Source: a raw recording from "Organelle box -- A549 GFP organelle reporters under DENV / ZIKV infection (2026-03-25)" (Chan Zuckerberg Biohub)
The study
Live A549 human lung adenocarcinoma cells, each well carrying one GFP-tagged organelle marker, were imaged in 3D every 6 h on a spinning-disk confocal with dengue virus, with Zika virus, or uninfected (two wells).

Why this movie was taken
It is one of nine fields from dengue well C1 with the NPM1 marker, part of a set covering several markers and conditions; it was not chosen for what it shows. Left: GFP-tagged NPM1, a nucleolus marker, as a maximum projection that may not span the whole cell depth (gamma 0.7, fixed contrast; brightest parts can saturate). Right: label-free phase of the same field, one plane, reconstructed from brightfield. 0.353 µm per pixel. Four frames, at 0, 6, 12 and 18 h after the first; filming began a few hours after virus was added, dose not given. No channel reports which cells are infected. Cells can move, divide or detach unseen between frames. No correction for bleaching, drift or focus. Fields of one well may overlap and are not independent replicates. Uninfected and Zika movies share the layout.
Question the movie was meant to answer (inferred; the record states none): in a dengue-infected well, do the NPM1 signal and the cells' number, shape and appearance change over 18 h, and if so how?

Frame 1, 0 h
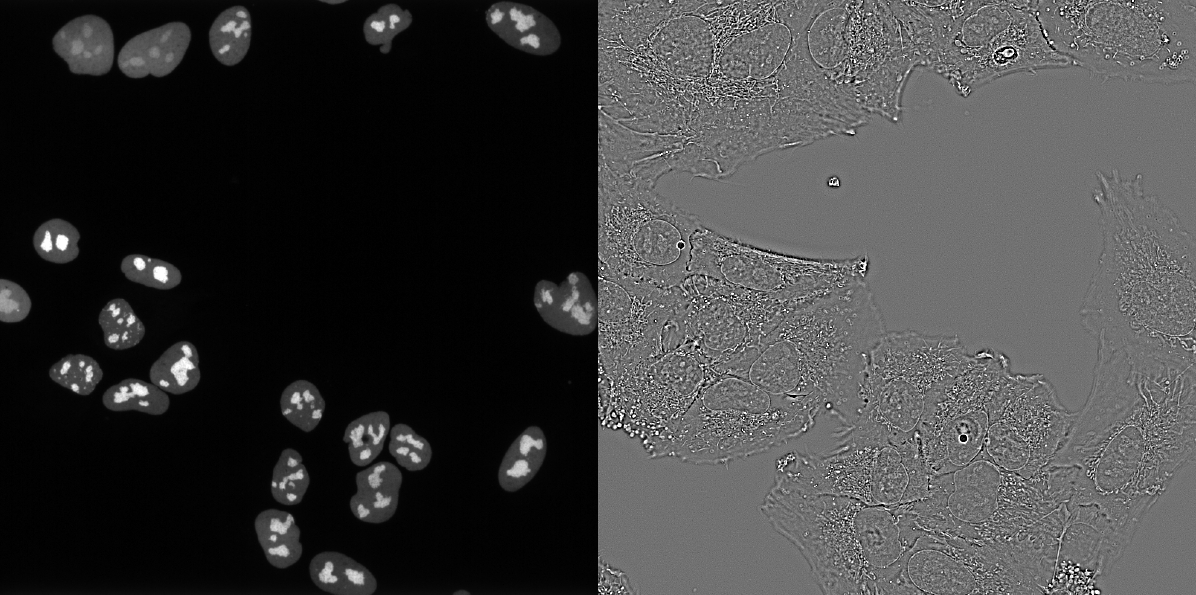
These A549 lung carcinoma cells build ribosomes in nucleoli, liquid-like condensates where rRNA is transcribed, processed and packed into subunits. NPM1 scaffolds their outer granular component and exchanges continually with the nucleoplasm, so GFP-NPM1 reports both nucleolar shape and how much protein is held there. Dengue replicates its RNA on ER membranes in the cytoplasm, but in other work part of its capsid protein also enters nuclei and nucleoli (PMC3164731). The experiment asks whether infection disturbs this compartment or the cells; which cells are infected is unknown.

A few hours after virus addition, most of the roughly 20 nuclei hold several irregular, lobed nucleoli over a dimmer nucleoplasmic pool, as expected of active, partly fused nucleoli. Cells differ already: two neighbours have a pair of compact, very bright nucleoli, while two large nuclei and an oval one cut by the field edge show weak contrast between nucleolus and nucleoplasm, about twofold against five- to sevenfold in most. The two large nuclei contain no less NPM1 in total than their neighbours, so a larger share is nucleoplasmic, whatever the cause. Two adjacent nuclei carry many small foci besides larger nucleoli, and around these two a faint NPM1 signal remains in the cytoplasm. That fits sister cells re-importing NPM1 and rebuilding nucleoli after mitosis better than stress. One nucleus has a small bleb.

In phase, the cells remain flat and attached in islands with spread lamellae. A few contain vacuole-like bodies, and granular clusters at two margins may be blebbing cells, but widespread cell death is not evident.

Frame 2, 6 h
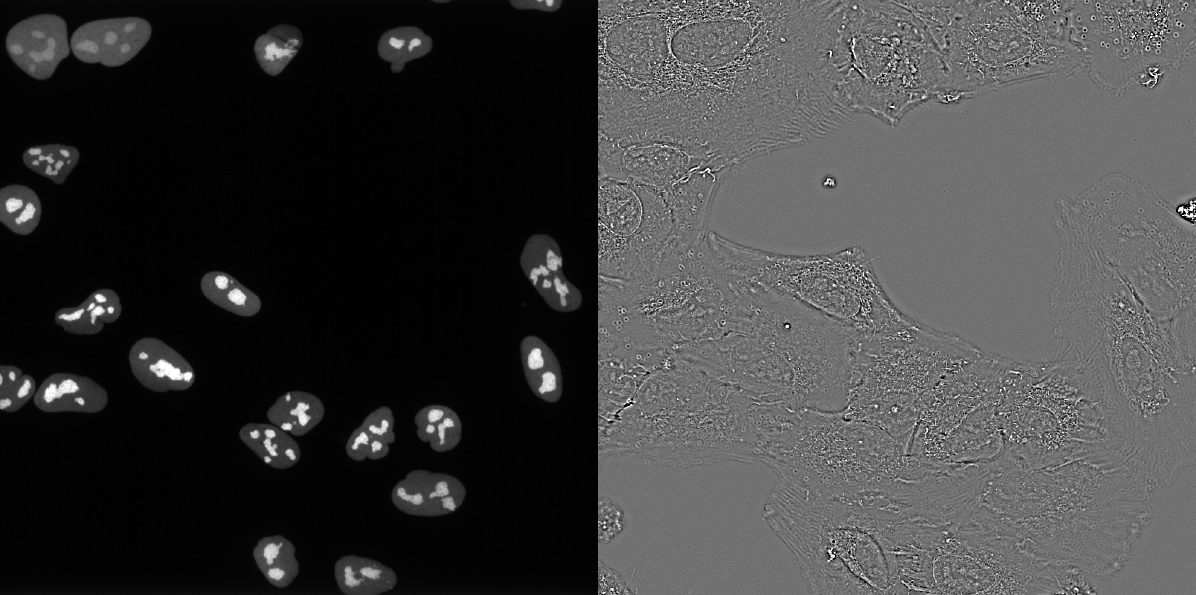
The nucleoli are still holding NPM1 and cells keep moving, with no field-wide sign of nucleolar disruption. About 20 nuclei remain, nearly all with dense, lobed nucleoli over a dim nucleoplasm; a general release of NPM1 would have raised that nucleoplasmic pool.

The two neighbouring nuclei with many small foci are no longer seen in that form, and the faint cytoplasmic NPM1 around them has gone. If two nuclei now nearby, one bent and one cut by the field edge, are the same cells, nuclear import has finished and their foci have merged into fewer, larger nucleoli. That favours liquid-like coalescence after mitosis over lasting stress, though six-hour gaps leave identity uncertain. Both nuclei with compact, bright pairs appear to persist, one now at the field edge, and the spread cell across the gap has condensed its nucleoli into a similar pair. The nuclear bleb and the two weak-contrast nuclei also remain, so these are lasting differences between cells. One nucleus beside the gap is newly creased, with its nucleolus distorted along the fold, probably squeezed by its contracted cell.

Cells have migrated and spread, filling the notch between two islands that already touched, along a smooth, concave edge. One granular marginal cluster has gone and the other is smaller at the field edge, so their fate is unknown. Infection may be early, sparse or simply invisible to NPM1.

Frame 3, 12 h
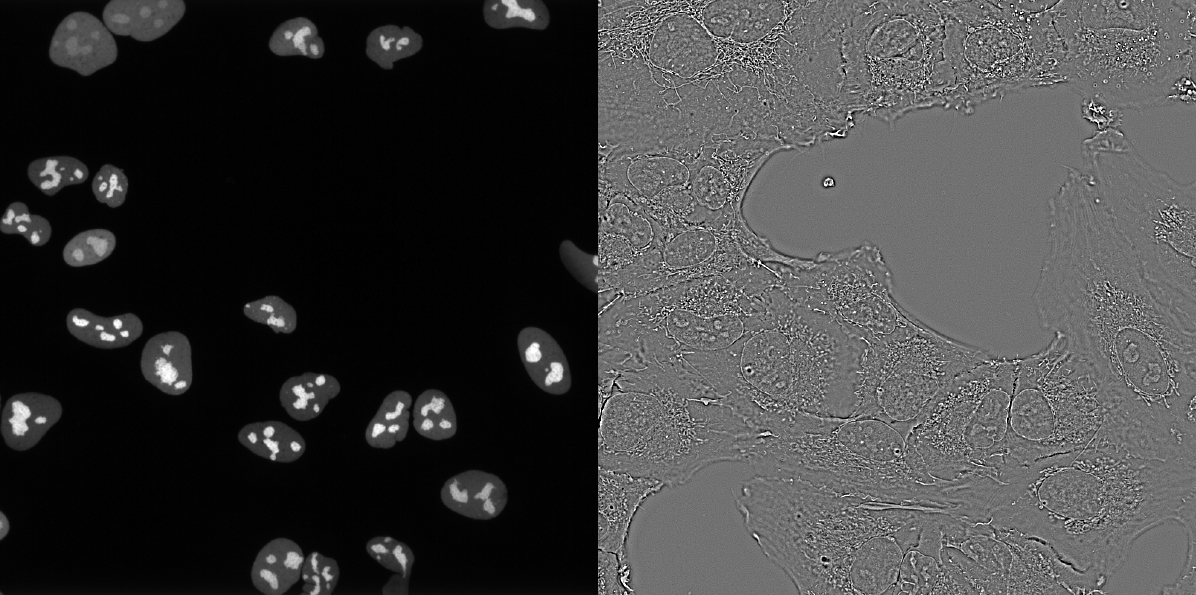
Most nuclei still concentrate NPM1 in nucleoli that remodel by fusing and changing outline, so there is still no field-wide release. The main exception is one oval nucleus near the field edge, with a raised nucleoplasmic pool and dim, broad nucleoli. NPM1 moving into the nucleoplasm is a known mark of nucleolar stress (PMC5133708), but an oval nucleus in the same state, with the same roughly twofold contrast, lay at this edge at 0 h. The same cell wandering back into view is therefore at least as likely as a new release.

Neither of the two neighbouring nuclei with compact, bright pairs can now be recognised. Near the place of one, and farther toward the field edge, lie two small nuclei with ragged nucleoli and tiny foci, each with about two thirds of the usual nuclear area and NPM1. They may be products of division, though they lie about 70 µm apart and no mitosis was captured. The spread cell across the gap still has its bright pair.

The two large weak-contrast nuclei appear to share one cytoplasm and one mitochondrial network, so a common cell state probably explains their match better than separate infections.

Cells still spread, reducing open ground from roughly 27% of the field to 19%. They hold their sheet under apparent tension, rounding the gap's margin into a smooth arc, without widespread detachment.

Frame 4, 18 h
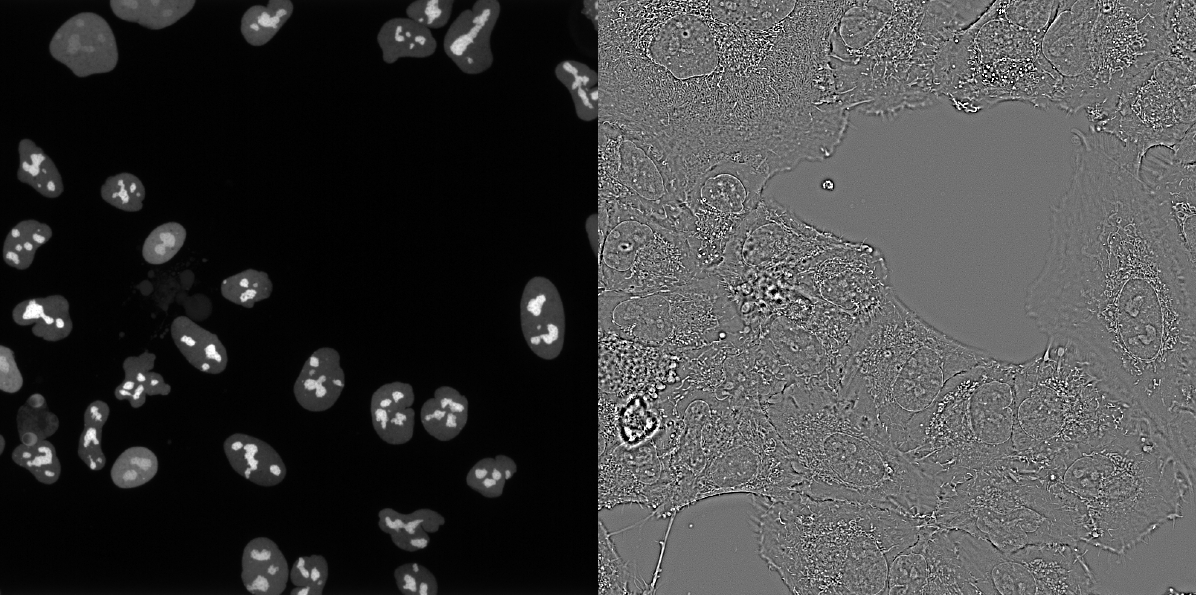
Two cells in the left island now appear to be dying, the first clear damage in this field. One has lost its nucleoli, leaving a dim, diffuse NPM1 signal with two brighter-rimmed globules, and its body is contracted and strongly contrasted in phase. The other is a faint cluster of spheres and specks over a clumped, vacuolated mass. Mitosis also disperses NPM1, but this fragmentation better fits apoptosis or later membrane rupture, with NPM1 degraded or leaking out. Dengue could be responsible, but so could ordinary turnover.

Several surviving nuclei are now strongly deformed: one is star-shaped, one constricted like a dumbbell, and others, including one well away from the deaths, are deeply cleft. All keep dense nucleoli, so the nuclear envelope is changing shape without NPM1 release; crowding, traction on the nucleus or a weakened lamina could do this. The oval nucleus with a raised nucleoplasmic pool appears to survive unchanged, and two similar ones lie in the same island, one at the field edge beside a cytoplasm packed with coarse granules. They are probably arrivals from the edge, which favours a standing difference between cells over spreading stress.

More nuclei are in view, about 30, through migration or unseen division, and cells have advanced until open ground is about 15% of the field. Nucleolar loss thus accompanies individual deaths rather than spreading across the field, and two deaths are too few to assign to the virus.

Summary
Nucleoli assemble ribosomes in condensates whose outer layer is built around NPM1, which exchanges with the nucleoplasm. Dengue replicates in the cytoplasm, although other work places its capsid protein in nucleoli too (PMC3164731). Throughout these 18 h most A549 cells kept dense, irregular nucleoli over a dim nucleoplasm. Two nuclei with many small foci and a faint cytoplasmic NPM1 signal at 0 h were not seen that way at 6 h; nucleolar rebuilding after mitosis is the likeliest explanation, although identity is uncertain. Nucleoli changed outline between frames, as expected of condensates that fuse and are reshaped by transcription. A few nuclei had a raised nucleoplasmic pool. One already lay at the field edge at 0 h, so this state need not develop late. The cells migrated, filled the notch between touching islands by 6 h and held a smooth, probably contractile edge at 12 h. By 18 h two cells in the left island appeared to be dying, their nucleoli gone, and several surviving nuclei were deeply lobed, star-shaped or constricted while keeping dense nucleoli.

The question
Partly. The NPM1 pattern did not change across the field: typical contrast between nucleoli and nucleoplasm stayed five- to sixfold in every frame, and clear loss was confined to two probable deaths at 18 h. About 20 nuclei were visible at 0 and 6 h, about 24 at 12 h and about 30 at 18 h, from division, immigration or both. Cells stayed mostly flat and attached, and open ground shrank from about 31% to 15% of the field. The movie therefore argues against rapid, widespread nucleolar disruption or cell loss in this field. Three uninfected fields of the same set also contain raised-pool nuclei and cells with many small foci, so neither marks infection. None of the three showed comparable NPM1 fragments at 18 h, but a few fields cannot show that dengue caused the deaths or left infected nucleoli unaffected, because infection is unmarked. Six-hour gaps also hide most cell fates.

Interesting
1. The large spread cell with two weak-contrast nuclei appears binucleate in all four frames. Failed cytokinesis or cell fusion could explain it. Its nuclei hold no less total NPM1 than others, but contrast fell from about 1.9-fold to 1.6-fold, so shared cell state, not low expression, may set its weak nucleoli. Binucleation is likely; the cause is unknown. Membrane and DNA labels, NPM1 immunostaining and faster imaging would test this.

2. Oval nuclei with a raised NPM1 pool occur at 0, 12 and 18 h. They could reflect expression level, cell-cycle stage or nucleolar stress. I am moderately sure of the state, not its cause; similar nuclei in uninfected fields mean infection is not required. Viral antigen staining, nascent rRNA labelling and total-NPM1 measurement could separate these.

3. Lobed and constricted nuclei become conspicuous by 18 h here, and more so in two other fields of the same dengue well; three uninfected fields showed fewer, though some. Crowding, migration or infection could deform nuclei, and touching nuclei and well differences make this only suggestive. Lamin and viral RNA reporters with density-matched wells would test it. At 18 h the two probable deaths share an island with the star-shaped nucleus, which may be chance. I also cannot follow either originally neighbouring bright-pair nucleus beyond 6 h; the pair seen at 12 h belongs to the spread cell across the gap.

